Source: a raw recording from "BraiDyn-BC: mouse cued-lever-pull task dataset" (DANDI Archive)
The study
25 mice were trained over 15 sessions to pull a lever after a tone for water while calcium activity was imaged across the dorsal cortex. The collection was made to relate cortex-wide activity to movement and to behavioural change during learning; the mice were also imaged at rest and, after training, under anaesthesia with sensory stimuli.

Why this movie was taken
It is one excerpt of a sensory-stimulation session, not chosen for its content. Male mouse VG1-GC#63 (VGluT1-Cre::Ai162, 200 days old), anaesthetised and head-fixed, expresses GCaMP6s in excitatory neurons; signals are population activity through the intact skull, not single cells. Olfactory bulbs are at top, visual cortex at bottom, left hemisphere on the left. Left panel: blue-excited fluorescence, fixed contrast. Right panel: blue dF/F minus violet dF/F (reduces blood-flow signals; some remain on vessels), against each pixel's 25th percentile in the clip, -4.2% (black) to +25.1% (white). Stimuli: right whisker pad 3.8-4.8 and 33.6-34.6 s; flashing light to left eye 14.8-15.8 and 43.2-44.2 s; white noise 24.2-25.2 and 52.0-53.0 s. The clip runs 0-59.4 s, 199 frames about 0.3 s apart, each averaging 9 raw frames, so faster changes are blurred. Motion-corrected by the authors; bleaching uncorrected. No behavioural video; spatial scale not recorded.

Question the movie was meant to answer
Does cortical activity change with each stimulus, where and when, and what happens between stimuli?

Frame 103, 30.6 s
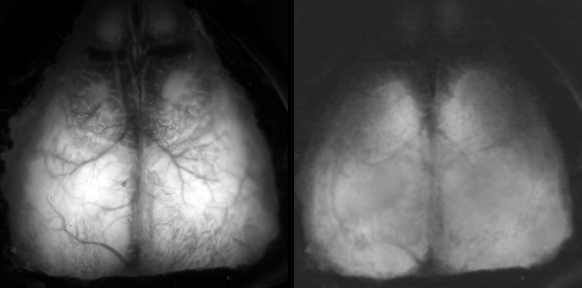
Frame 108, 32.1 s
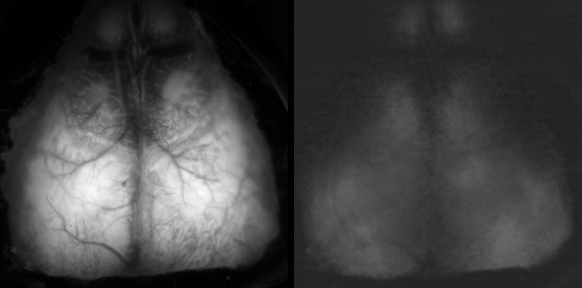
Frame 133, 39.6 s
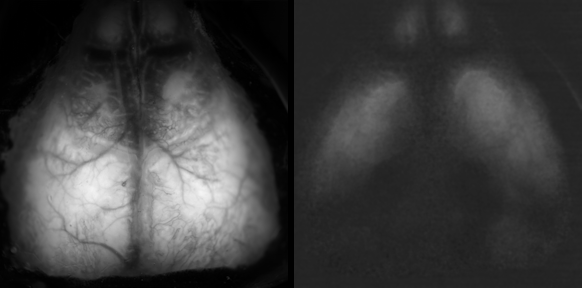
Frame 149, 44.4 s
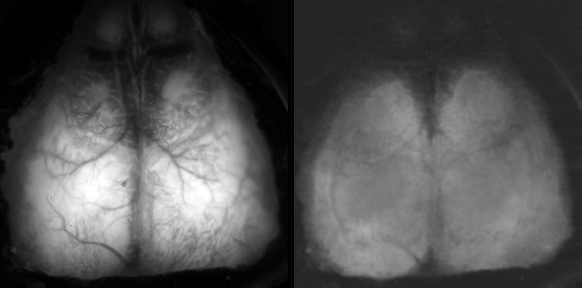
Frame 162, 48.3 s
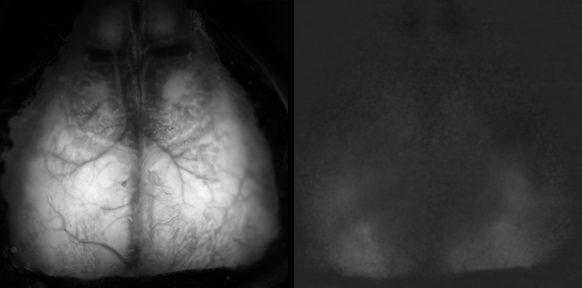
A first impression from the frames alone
A bilateral frontal-lateral wave stays inside a sharp border and dies in place. Seen: by 39.6 s only an oblique band from frontal to anterolateral cortex is active on both sides, mirror symmetric, with a well-defined inner edge; posterior cortex is nearly silent and the band fades by 40.5 s without spreading. Notes record a brief rise in the same band at 17.7 s and wave starts from it at 19.2 and 23.7 s. Inference: the border may mark where posterior neurons were still refractory, or a real network boundary. The band plausibly covers frontal motor and face/mouth somatosensory cortex, so a small unrecorded orofacial movement or a lighter moment of anaesthesia is another explanation. A slow wave confined symmetrically to one network while the rest is silent is more structured than a simple global up/down alternation.

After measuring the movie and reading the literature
Frontal-lateral cortex pulses alone after brain-wide waves
In an anaesthetised mouse, a mirror-image strip of front-and-side cortex repeatedly switches on while the rest is quiet; in this animal such pulses stayed confined mostly when the back of the cortex had just been active and spread when it had been silent for longer, which suggests, without proving it, that tired cortex stops them.

Two things should come first. There was no face video, atlas or violet channel, so cause and area names are untested. And the most interesting test was devised after seeing these data and was not significant in the other two mice.

In anaesthetised mouse cortex, activity alternates between silence and broad waves. The first reader noticed that near 39.6 s only a mirror-symmetric frontal-to-anterolateral strip was bright. That is real, appears in raw blue light, and is not movement or saturation. It is not a lone wave, though. A wave starts parietally near 37 s, covers medial and posterior cortex and reaches the strip late. Once posterior input has ended, the strip receives a second pulse at 38.7-39.3 s; what is seen at 39.6 s is mostly its decay. The edge is broad and moves between events.

The strip is active alone in 7 runs in this clip and 9 in the same mouse two days earlier, with similar shape. In this mouse it is the most often confined of the six zones compared, and a decomposition finds it under anaesthesia and awake. In GC#52 there were 16 runs; in GC#127 only 3, and there visual cortex was confined more often, so the claim does not extend to every animal. Many runs are a single 0.3 s frame.

What keeps a pulse confined? In mouse GC#63, runs after at least 1.5 s of posterior silence were followed promptly by a posterior wave in 5 of 5 cases; after shorter silence in 2 of 10 (p=0.007). The other two mice lean the same way, 4 of 4 against 8 of 14 (p=0.25). Longer silence raises the chance of a posterior wave anyway, 24 of 77 against 17 of 104 moments when the strip was also quiet. This fits the reader's first idea, that posterior cortex was still refractory, combined with a recurring network zone. It weakens a fixed wall. My earlier view that waves skip the strip failed: none of 33 posterior waves in this mouse did.

Pulses are not stimulus-locked: 0 of 16. Small mouth movements remain possible, since the awake strip is stronger near licks.

The passages read of the source paper describe evoked maps, not these waves. The nearest paper opened already says slow waves can be local, but analysed only events covering half the field and did not see far frontal and lateral cortex. This is a new case of a known kind. Full sessions from all 25 mice could test the silence rule on fresh data.

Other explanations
1. A purely anatomical boundary that keeps the pulse in, with no role for recent activity: about 20%. Against: 5 of 5 late pulses in GC#63 were followed by posterior activity, the edge is broad and moves. For: same footprint repeats.
2. Orofacial movement or a lighter moment of anaesthesia drives the band: about 15%, untested. For: the awake same-mouse band-minus-rest signal is higher around licks (1.35 v 0.40), though pulling overlaps licking. Against: pulses sit within slow-wave alternation.
3. Only the late trailing edge of the posterior wave: late arrival is true of this event, but a second pulse exists. Nor is lateness typical: the band lagged in only 3 of 16 and 3 of 17 posterior waves and led in 5 and 8.
4. Sensory response: 0 of 16 runs in GC#63 began within 1.2 s after a stimulus, about 1.7 expected. Unlikely.
5. Blood flow, motion or display artefact: about 2%.

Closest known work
NEAREST, opened in part: PMC5401891 (Shimaoka 2017). Same: stereotyped cortical slow-wave motifs in anaesthetised mice; its introduction already says slow waves can be locally restricted and form a continuum with global ones. Differs: analyses only events covering at least 50% of the window; very lateral and frontal cortex was outside the view. Left as new: a repeated bilateral frontolateral confined pulse, and a hint that its spread depends on recent posterior activity.
PMC8055070 (Liang 2021, opened in part): stereotyped sources and sinks; states spontaneous activity crosses area boundaries without being affected. Our moving, broad edge and the 5 of 5 spreading runs do not contradict this.
PMC10011502 (2023, opened in part): ketamine/xylazine waves; requires at least 75% of pixels, so confined events are excluded.
PMC5328594 (Xiao 2017, opened in part): recurring consensus motifs, anaesthetised and awake.
PMC7329332 (opened in part): rat BOLD compartmentalised under medetomidine, cortex-wide in isoflurane slow waves.
PMC8285666 (opened in part): lick-related tongue-jaw cortex and ALM; supports the area guess only.
PMC7835516 (abstract only): local onset in rat burst suppression.
PMC6608481 (Vanni & Murphy 2014): could not be opened.

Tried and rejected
Withdrawn after checking:
- 'Waves skip the band' in GC#63: 0 of 16 and 0 of 17 posterior waves left the band fully silent. Single frames sparing a matching zone exist (Dice 0.75-0.92) but reflect delayed entry. It did occur in GC#127 (5 of 18) and GC#52 (1 of 24).
- 'Refractory cortex is insufficient': the band pulses after long silence, which I first used against it, did not stay confined (5 of 5 were followed by a posterior wave). Only 10 of 35 band-only runs in the four anaesthetised clips followed at least 1.5 s of posterior silence (3/7, 3/9, 2/3, 2/16; 5 of 31 at decay 0.84).
- 'Band is special in every mouse': contradicted by GC#127.
Also: sharp border not supported; edge against silence length unresolved and confounded with amplitude; violet-channel test not possible; Kuroki 2018 not found.

